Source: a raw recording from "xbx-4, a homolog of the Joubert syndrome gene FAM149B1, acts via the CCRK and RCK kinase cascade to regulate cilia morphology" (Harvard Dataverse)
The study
XBX-4 is the C. elegans homolog of the Joubert syndrome protein FAM149B1. The authors filmed GFP-tagged XBX-4 in sensory cilia of live worms, wild type or dyf-18 mutant (DYF-18 is the worm's CCRK kinase), in amphid and AWA neurons (head) and phasmid neurons (tail). The collection was made for kymographs and particle-velocity measurements. All recordings are deposited, including those filed as not moving or discarded, so movement should not be assumed.

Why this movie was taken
It is one of several recordings of phasmid cilia in the dyf-18 mutant. Grey is XBX-4::GFP, expressed from the xbx-4 promoter (promoter and tag order inferred from the file name). The field can also include dendrites and tissue autofluorescence. One channel (488 nm), one focal plane, full field 512 x 512 px, 0.133 µm per pixel; 200 frames, 0.301 s apart, 0 to 59.9 s. No stimulus is recorded; age, immobilisation and body orientation are unknown. Lightly smoothed, one fixed contrast with gamma 0.5 (brightest spots may clip), no bleach correction; no drift or focus correction was applied in preparing this version.

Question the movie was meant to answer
In a dyf-18 mutant, where is XBX-4::GFP in the phasmid cilia, and does any of it move along them during the recording?

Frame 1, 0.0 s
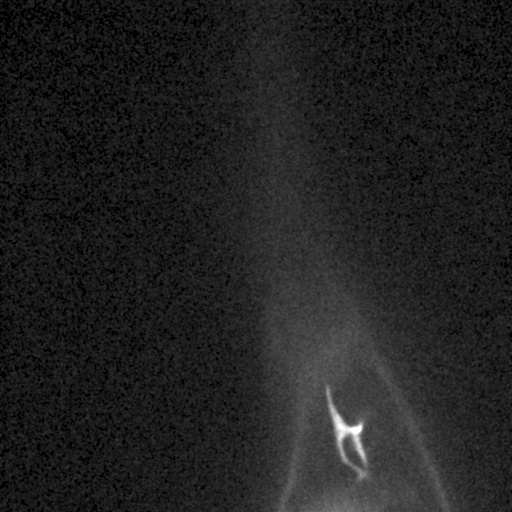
The phasmids are paired chemosensory organs in the worm's tail. On each side, PHA and PHB send dendrites backward, and each dendrite ends in a cilium inside a glial channel. In wild-type worms, intraflagellar transport (IFT) serves these cilia: kinesin-2 motors carry trains from base to tip, and dynein returns them. DYF-18, the CCRK kinase, limits ciliary length by activating the kinase DYF-5; in other work its loss lengthens cilia [PMC9391949]. This recording asks where XBX-4::GFP sits without DYF-18, and whether any of it travels along the axoneme.

At the start, XBX-4::GFP is strongly concentrated in one small group of joined processes in the tail, while the surrounding tissue gives only diffuse haze, some of it probably autofluorescence. The protein fills the processes almost continuously, with its strongest signal where they meet; a tapered arm extends from one side of this junction and two thinner arms converge on the other. The body narrows toward the tapered arm, so that arm points posteriorly. In wild-type and other dyf-18 recordings of this set, the brightest swelling likewise sits at the front of a tapering process that points toward the tail spike. The junction is therefore probably the ciliary base region, the tapered arm a cilium and the paired arms dendritic endings, although there is no base marker. A bright base is also not special to the mutant. A single frame cannot reveal transport.

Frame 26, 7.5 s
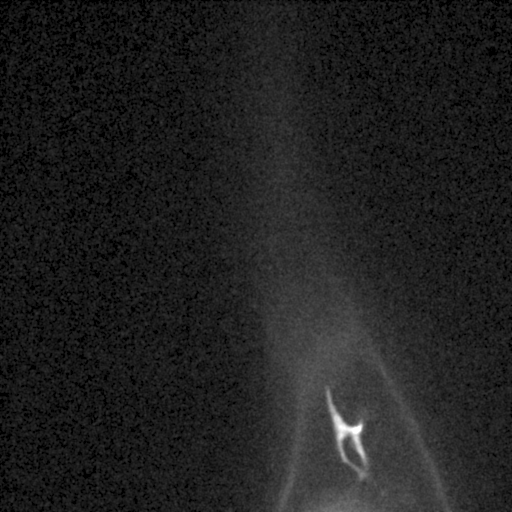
The phasmid processes keep XBX-4::GFP in nearly the same distribution over these 7.5 s, so most of the visible protein is a standing pool. The junction remains richest, the tapered arm and paired arms stay almost continuously filled, and no distinct particle can be followed along them. Steady fluorescence does not mean that every molecule is held in place: molecules could be exchanging within the pool without changing its overall shape.

These views do not rule out transport. In wild-type worms, IFT trains move at roughly 1 µm/s, so one could cross the roughly 6 µm tapered arm within this interval, and a dim train would be hard to see against so much protein. The arms look slightly dimmer while the junction stays bright. Bleaching probably explains this better than transport into the junction, whose brightest part is clipped and so cannot show its own loss.

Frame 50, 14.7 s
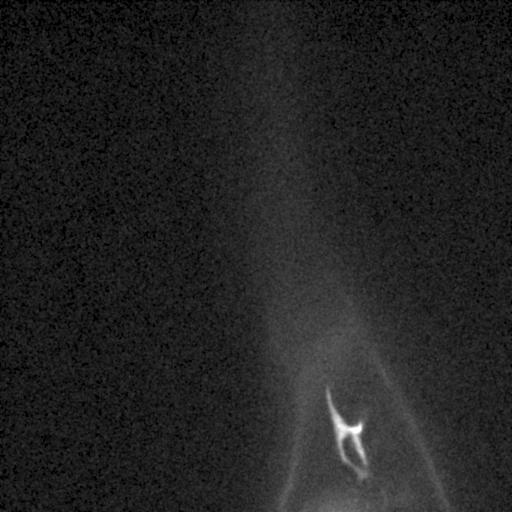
The phasmid neurons still hold XBX-4::GFP as a standing pool, now with no net redistribution visible over almost 15 s. The tapered arm keeps its length and graded brightness, the junction stays richest, and no particle can be followed. At about 1 µm/s, wild-type trains would have had time to cross this arm more than once. Trains may be slower without DYF-18: in two other dyf-18 recordings of this set, XBX-4 features move from base toward tip at only about 0.15–0.3 µm/s, which would need 20–40 s for this arm. The lack of visible traffic is therefore weak evidence. The arms are a little dimmer all along, as bleaching would make them.

The "junction" is better described as two adjoining processes linked by a bright bridge: one continues into the tapered arm, the other ends in a short, bright stub. Averaged over these 15 s, a faint haze continues the stub's line for about 2 µm. They may be the PHA and PHB endings, with the stub a cilium leaving the focal plane or a shortened one. One plane cannot separate these, so the stub is not evidence of a mutant ciliary defect.

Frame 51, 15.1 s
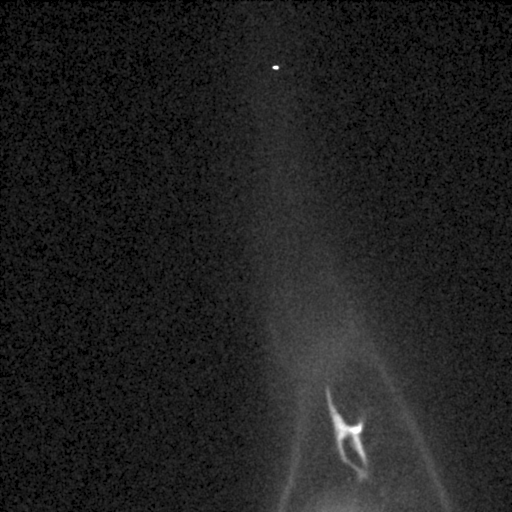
The phasmid neurons hold XBX-4::GFP just as before: the tapered arm, the bridge with its bright stub, and the paired arms keep their shape and relative brightness. This step is only about one frame, in which a train at the wild-type rate of about 1 µm/s would advance roughly 0.3 µm, about two pixels. The lack of visible change therefore fits a standing pool but adds almost nothing to the case for or against transport.

A compact, intense spot does appear within the faint tail haze, about 40 µm beyond the end of the tapered arm. XBX-4 leaving the cilia is not a plausible source, because nothing links the spot to these processes and IFT could not cover that distance in 0.3 s. Its sudden, sharply bounded appearance suggests a detector hit, such as a cosmic ray, though a passing fluorescent particle is possible. If it is gone in the next frame, a detector hit becomes more likely.

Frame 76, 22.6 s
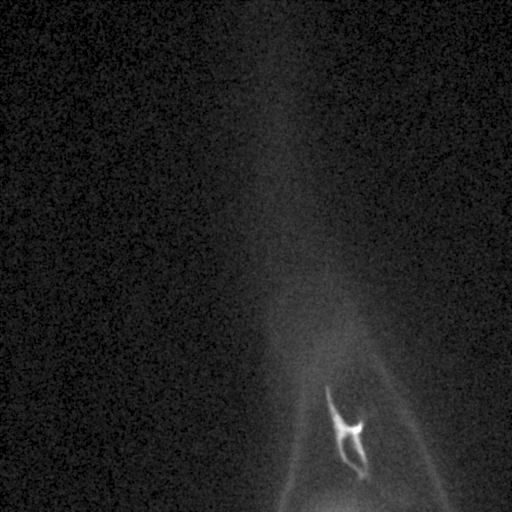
The phasmid neurons still keep XBX-4::GFP in the same places after nearly 23 s. The tapered arm has not shortened or lost its graded signal, the bright stub remains richest, and no particle can be followed. Free protein could diffuse across a process this short within seconds to tens of seconds, so a lasting gradient need not depend on transport. The arm may simply hold less protein where it is thinner, or XBX-4 may bind more strongly near the junction. Total signal cannot separate these, and photobleaching recovery would test exchange directly.

The brightest patch at the stub is slightly smaller, and the tapered arm, the paired arms and the surrounding tissue are all dimmer than at the start, the arms by roughly a fifth. Such a shared decline fits bleaching far better than XBX-4 moving between them; the stub's core looks steady only because it is clipped.

The isolated spot was already gone at 15.4 s, one frame after it appeared, and left no track, which favours a detector hit over a fluorescent particle.

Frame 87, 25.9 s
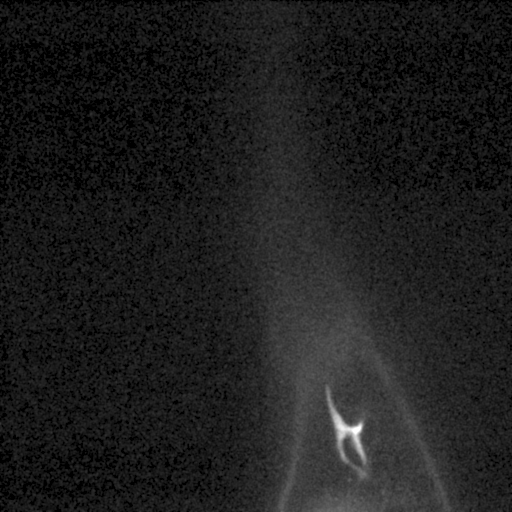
The phasmid neurons still hold XBX-4::GFP as a standing pool, with no net redistribution in these 3.3 s. The tapered arm keeps its length and graded signal, the bridge and bright stub stay richest, and no particle can be followed. A train at the wild-type rate would cover about 3 µm, half the arm, so this short interval adds little to the case against transport.

The arm below the stub now fades before its meeting point with the other arm. Averaged over several frames, this last stretch has been losing signal gradually since the start, and by now about a third of it is gone. The decline is a little steeper than that of the other arm's middle part, so bleaching probably combines with a slight tilt out of focus; there is no sign of it retracting or of XBX-4 collecting elsewhere. The last frame's dimming runs in horizontal bands across worm and empty field alike, so it does not report loss of XBX-4.

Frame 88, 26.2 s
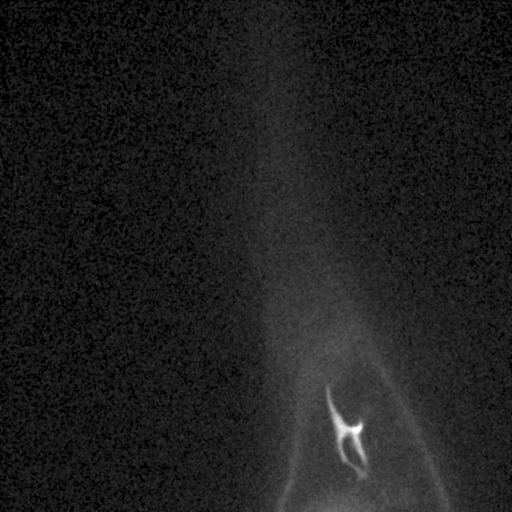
The phasmid neurons hold XBX-4::GFP unchanged over this single frame. The tapered arm keeps its length and graded signal, the bridge and stub remain richest, and no particle can be followed. A train at the wild-type rate would advance only about 0.3 µm, so this step says almost nothing about transport.

The dimming noted at 25.9 s has largely reversed, including in the empty field outside the worm. The processes themselves hardly changed, which points to the detector's baseline and not to the excitation light or to XBX-4. The stub's brightest patch looks slightly fuller and rounder, but that patch is clipped and the change is within frame-to-frame flicker, so it is not evidence of XBX-4 arriving there.

The arm below the stub still fades just short of the other arm's end, as expected from its slow loss of signal, with no visible retraction.

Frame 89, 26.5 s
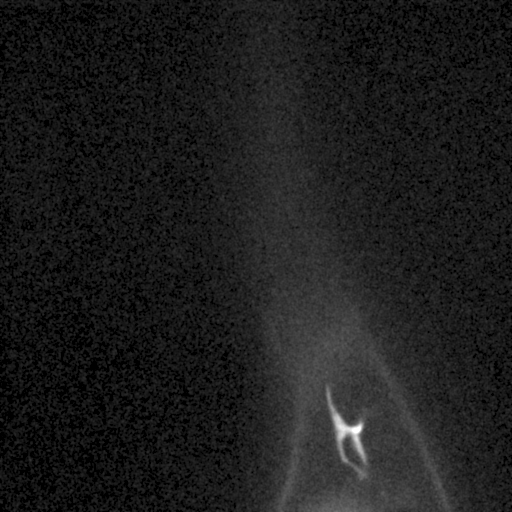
The phasmid neurons keep XBX-4::GFP in the same standing pool across this single frame. The tapered arm holds its length and gradient, the bridge and stub remain richest, and no particle can be followed. The stub's brightest patch, which looked fuller at 26.2 s, has not grown or spread into the bridge, so nothing suggests XBX-4 is building up there. The arm below the stub still fades just short of the other arm's end, without retracting. One frame is again too short to test for transport.

Part of the empty field outside the worm has darkened again while the processes stay nearly as bright, so this is not loss of XBX-4. The dimming is a recurring fluctuation of the detector's baseline, and small changes in the faint arms should be read against it.

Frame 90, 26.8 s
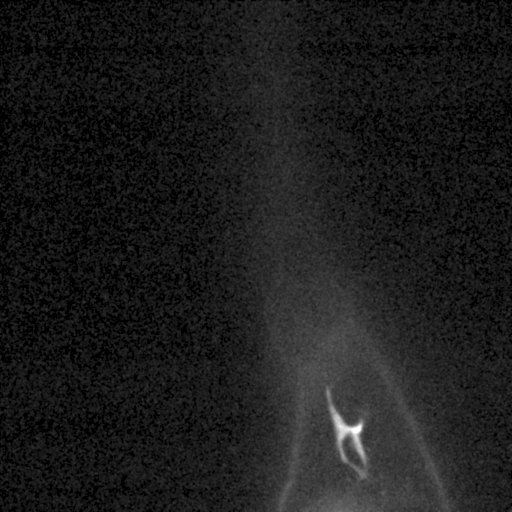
The phasmid neurons show no redistribution of XBX-4::GFP over this single frame. The tapered arm keeps its length and gradient, the bridge and bright stub stay richest, and no particle separates from the standing pool. The stub's outline looks marginally narrower, but its position and its link to the bridge are unchanged, so this is within frame-to-frame flicker and is not evidence of XBX-4 leaving. The arm below the stub still fades near the other arm's end, with perhaps a faint trace of signal continuing toward it. That trace is no stronger than frame-to-frame noise, so it says nothing about retraction or regrowth.

The largest change is again in the background, where broad bands darken the tail and the empty field by about the same small amount. This supports a fluctuating detector baseline over changing excitation, and it has no bearing on transport, which one frame is too short to test.

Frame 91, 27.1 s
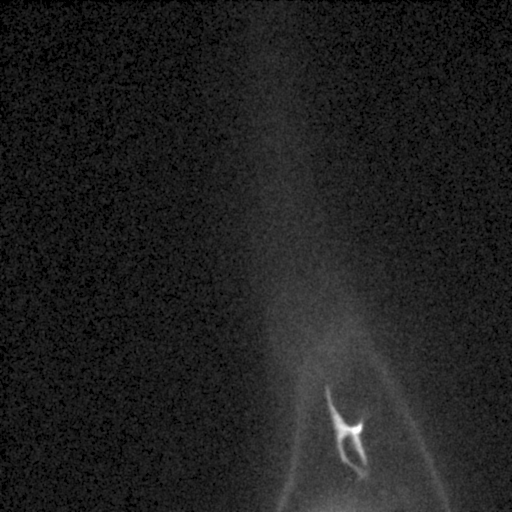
The phasmid neurons keep XBX-4::GFP in the same standing pool over this single frame. The tapered arm keeps its length and gradient, the bridge and bright stub stay richest, and no particle can be followed. At the wild-type rate a train would advance only about 0.3 µm, so this step cannot test transport.

The stub's free end tapers to a thin point, and a very faint haze continues beyond it for about 2 µm. It follows the stub's own line, some 45° away from the tapered arm. In one frame it is close to the noise, but averages over the recording so far show it in the same place, so it is real signal and not a flicker. It would fit a second cilium passing out of the focal plane better than one that is truncated, but it needs a focal series. The arm below the stub still fades near the other arm's end, without retracting.

The empty field has brightened again, continuing the baseline flicker, so faint signal is best judged over many frames.

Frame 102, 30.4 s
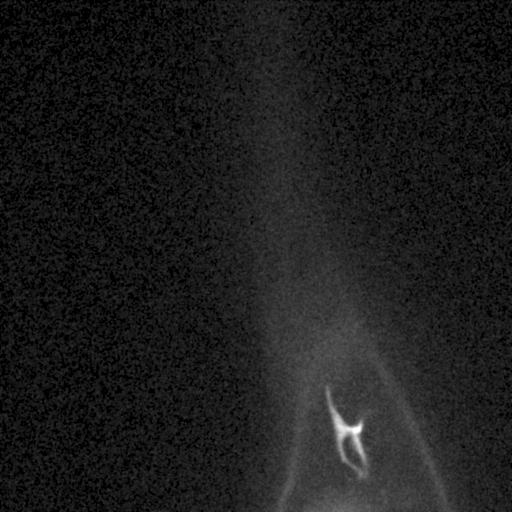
The phasmid neurons still hold XBX-4::GFP in the same standing pool after 30 s. The tapered arm keeps its length and gradient, the bridge and stub stay richest, and no particle can be followed. At about 1 µm/s a train could cover half the arm in this interval, so the lack of visible traffic is only modest evidence.

The arm below the stub can be traced a little closer to the other arm's end in this frame, but averages over neighbouring frames show no recovery of its signal. This is noise on a thin, dim process and not regrowth or refilling.

The faint haze beyond the stub is unchanged and still follows the stub's line, diverging from the tapered arm. A dim, out-of-focus continuation is plausible; whether it is a second cilium remains unresolved.

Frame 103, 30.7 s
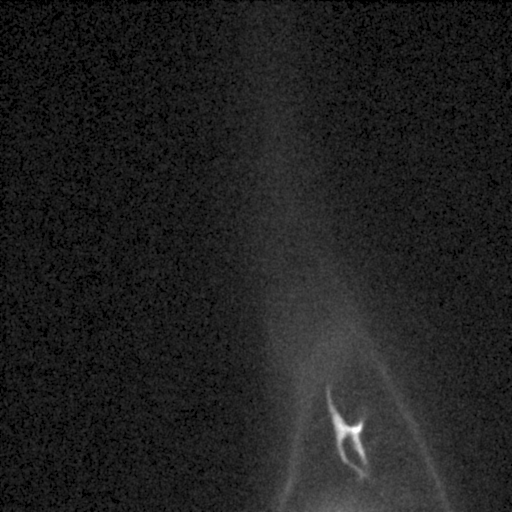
The phasmid neurons keep XBX-4::GFP in the same standing pool over this single frame. The tapered arm holds its length and gradient, the bridge and bright stub stay richest, and no particle can be followed; one frame is too short to test transport.

The arm below the stub again fades just short of the other arm's end, only 0.3 s after it could be traced closer to that point. A neurite is very unlikely to retract or empty of protein and refill that fast, so its last stretch is a thin process near the limit of detection. Its visibility in any one frame says little about where XBX-4 is.

The faint haze beyond the stub persists along the stub's line, so an out-of-focus continuation remains possible. The slight brightening of the empty field is the same baseline flicker.

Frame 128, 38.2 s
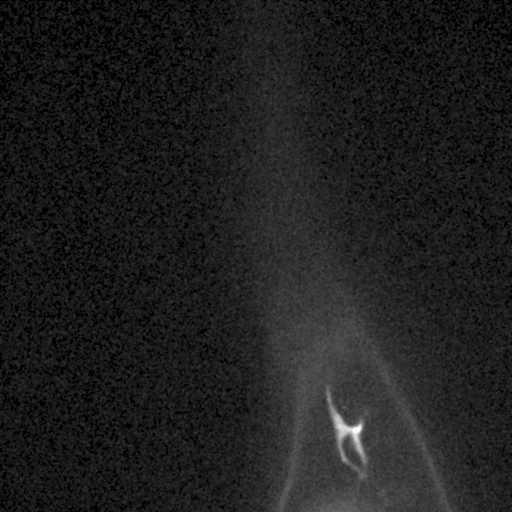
The phasmid neurons still hold XBX-4::GFP as a standing pool. Over these 7.5 s the tapered arm keeps its length, the bridge and stub stay richest, and no particle can be followed. A train at the wild-type rate could cross the whole arm in this time, but one moving at 0.15–0.3 µm/s, as in other dyf-18 recordings of this set, would cover only 1–2 µm. Another interval without visible traffic therefore suggests that any moving XBX-4 is dim against the pool or slow, but it does not show that IFT has stopped in the mutant.

The last stretch of the arm below the stub has kept losing signal and is now at about half its starting level, so the apparent link to the other arm's end is weaker than before, without any visible retraction. The haze beyond the stub holds its level and line, still compatible with a dim continuation.

A faint speck can be seen about 1 µm from the tapered arm, in the gap toward the stub. Averages show it at the same place and strength since the start, so it is a stationary granule in the tissue and not transport along the processes.

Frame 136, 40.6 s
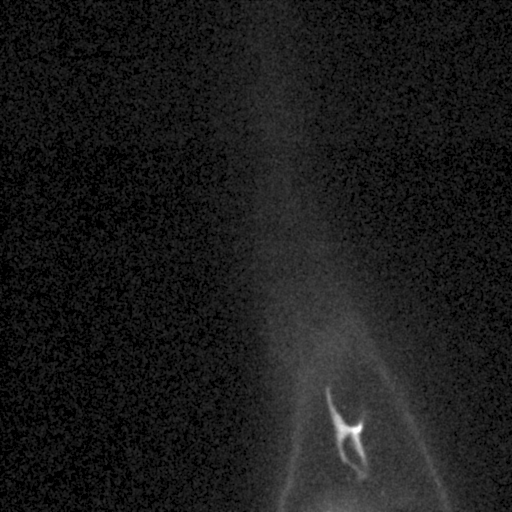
The phasmid neurons keep XBX-4::GFP in the same standing pool over these 2.4 s. The bridge and bright stub stay richest, the tapered arm keeps its filling, and no particle can be followed. A train at the wild-type rate would cover less than half the arm, so this adds little about transport. The arm's tip stays in place to within about 0.1 µm, so there is no sign of ciliary shortening.

The stub seems to grade more smoothly into the faint haze beyond it, and the arm below the stub seems to come closer to the other arm's end. Neither is a lasting gain: averaged over neighbouring frames, the haze is steady and the thin arm is still losing signal. A process leaving the focal plane, possibly the second cilium, remains a better reading of the stub than one that ends abruptly, because the haze has been there throughout.

The speck beside the tapered arm is in the same place with about the same signal, as expected for a stationary granule.

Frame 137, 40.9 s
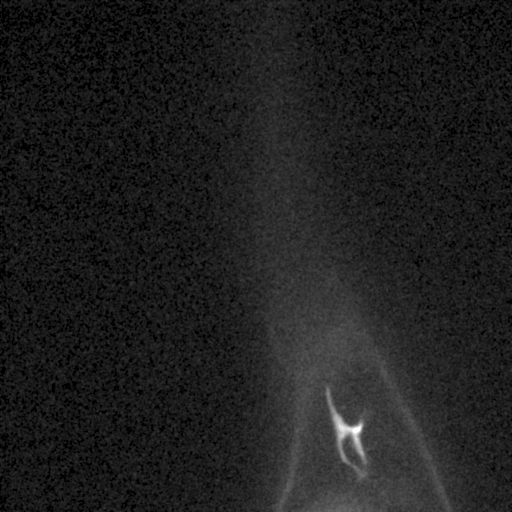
The phasmid neurons keep XBX-4::GFP in the same standing pool over this single frame. The tapered arm holds its length, the bridge and bright stub stay richest, and no particle can be followed; one frame is too short to test transport.

The arm below the stub again stops just short of the other arm's end, having nearly joined it 0.3 s earlier. This repeats the flicker seen at 30.7 s, and noise on a thin process near the detection limit is enough to explain it. The faint haze beyond the stub persists in the same place, still compatible with a dim continuation out of focus.

The speck beside the tapered arm is harder to pick out by eye, but its signal at that spot has not fallen since 40.6 s, so it is still there as a stationary granule.

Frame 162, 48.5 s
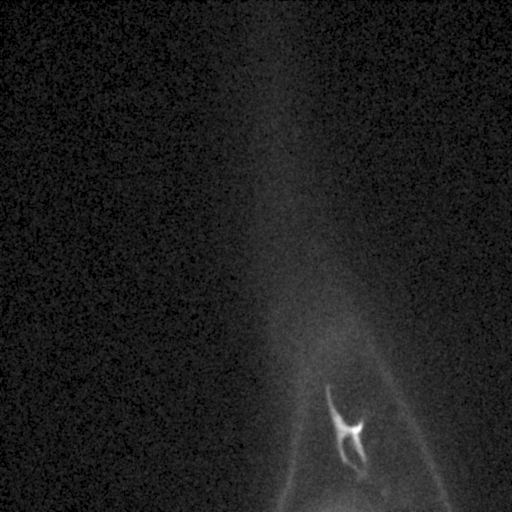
The phasmid neurons keep XBX-4::GFP in the same standing pool over these 7.5 s. The bridge and bright stub stay richest, the tapered arm remains filled, and no particle can be followed. A wild-type-speed train could cross the whole arm in this time, but a slow, brief or dim one could still be missed. The arm's tip looks about 0.2–0.3 µm farther out in this frame, yet its average position has hardly moved, so this is noise and not ciliary growth.

The end of the longer paired arm is dimmer, now at about half its starting level. The fall has been steady since the start and is shared by most of the processes, so bleaching, perhaps with some loss of focus, explains it better than XBX-4 leaving one segment. A faint, blurred spot lies about 3 µm beyond the paired arms' end. It has been there at the same strength throughout, and nothing connects it to the arms, so it is a stationary granule in the tissue. The haze beyond the stub is unchanged, leaving a second cilium unresolved.

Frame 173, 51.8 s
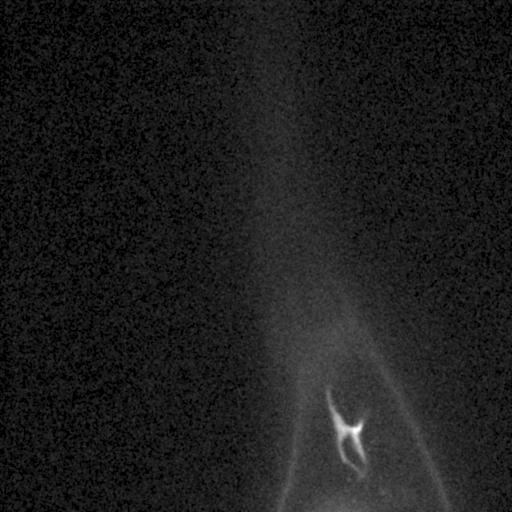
The phasmid neurons keep XBX-4::GFP in the same standing pool over these 3.3 s. The bridge and bright stub stay richest, the tapered arm remains filled, and no particle can be followed. A wild-type-speed train would cover about half the arm, so this adds little about transport.

The last stretch of the longer paired arm looks like a more continuous thin line in this frame, but its signal has not recovered: the end is still at about half its starting level and continues the same slow decline. There is no refilling to explain and no wave of signal moving into the segment. The tapered arm's tip is fainter in this single frame only, which is within noise.

The haze beyond the stub still continues its line at the same level, keeping an out-of-focus second cilium plausible. The spot beyond the paired arms keeps its position and brightness, as a stationary granule would.

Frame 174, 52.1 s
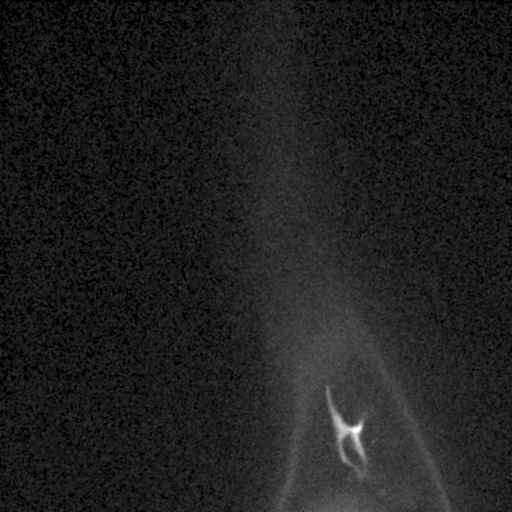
The phasmid neurons keep XBX-4::GFP in the same standing pool over this single frame. The bridge and bright stub stay richest and no particle can be followed. A wild-type-speed train would advance only about 0.3 µm, so this step cannot test transport.

The tapered arm's tip looks crisper and the last stretch of the longer paired arm fainter than 0.3 s earlier. Both differences are about as large as the noise between frames and neither lasts in averages, so they show neither ciliary growth nor protein moving from one end to the other.

The spot beyond the paired arms is unchanged at the same position. A second faint speck can be made out about 2 µm to the side of the arm below the stub. Averages show it there since the start, so it too is a stationary granule; it lies off the visible processes and is not evidence of IFT.

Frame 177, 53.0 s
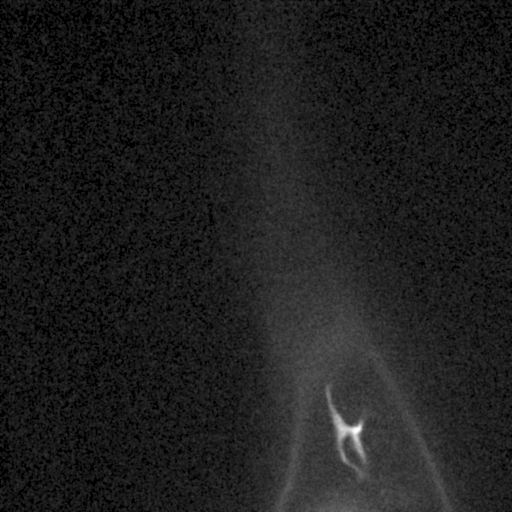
The phasmid neurons keep XBX-4::GFP in the same standing pool over these 0.9 s. The bridge and bright stub stay richest, the tapered arm keeps its length, and no particle can be followed. A wild-type-speed train would advance just under 1 µm, so a dim one could pass unseen against this pool.

The longer paired arm's last stretch looks a little more continuous before its diffuse end, while the tapered arm's tip has kept its brightness. These are again changes within noise, with no sign of XBX-4 being exchanged between the two ends.

The speck beside the arm below the stub and the spot beyond the paired arms keep their signal and position, even where the eye loses them in a single frame, which fits stationary granules. The haze beyond the stub persists, leaving a second, out-of-focus cilium possible.

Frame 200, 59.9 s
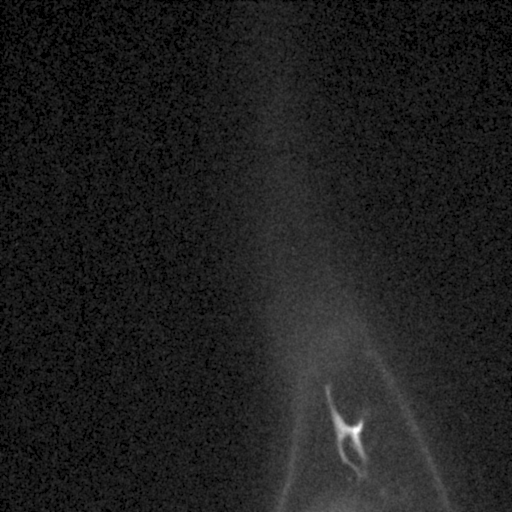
The phasmid neurons end the minute with XBX-4::GFP in the same processes they began with. The tapered arm keeps its length, the bridge and stub stay richest, and no particle can be followed in these 6.9 s. Most of the visible protein in this dyf-18 mutant is therefore a standing pool. Pooled over the whole minute, signal along the tapered arm shows a weak bias toward base-to-tip movement at about 0.5–0.7 µm/s. It is close to what focus flicker could produce, so it is a hint of sparse or dim trains and not a demonstration.

The pool has lost much of its fluorescence. The tapered arm's middle is down by more than half and its outer part by about a third, so the outer gradient has flattened, while the clipped stub hides its own loss. The surrounding tissue dimmed too, which fits bleaching. Focus has also drifted: the arm below the stub has become broader in the last 12 s and its final stretch is now at its faintest, no longer linked to the other arm, while the nearby body outline is sharper. The spot beyond these arms is unchanged, as a stationary granule would be, and haze still continues the stub's line, leaving an out-of-focus second cilium possible.

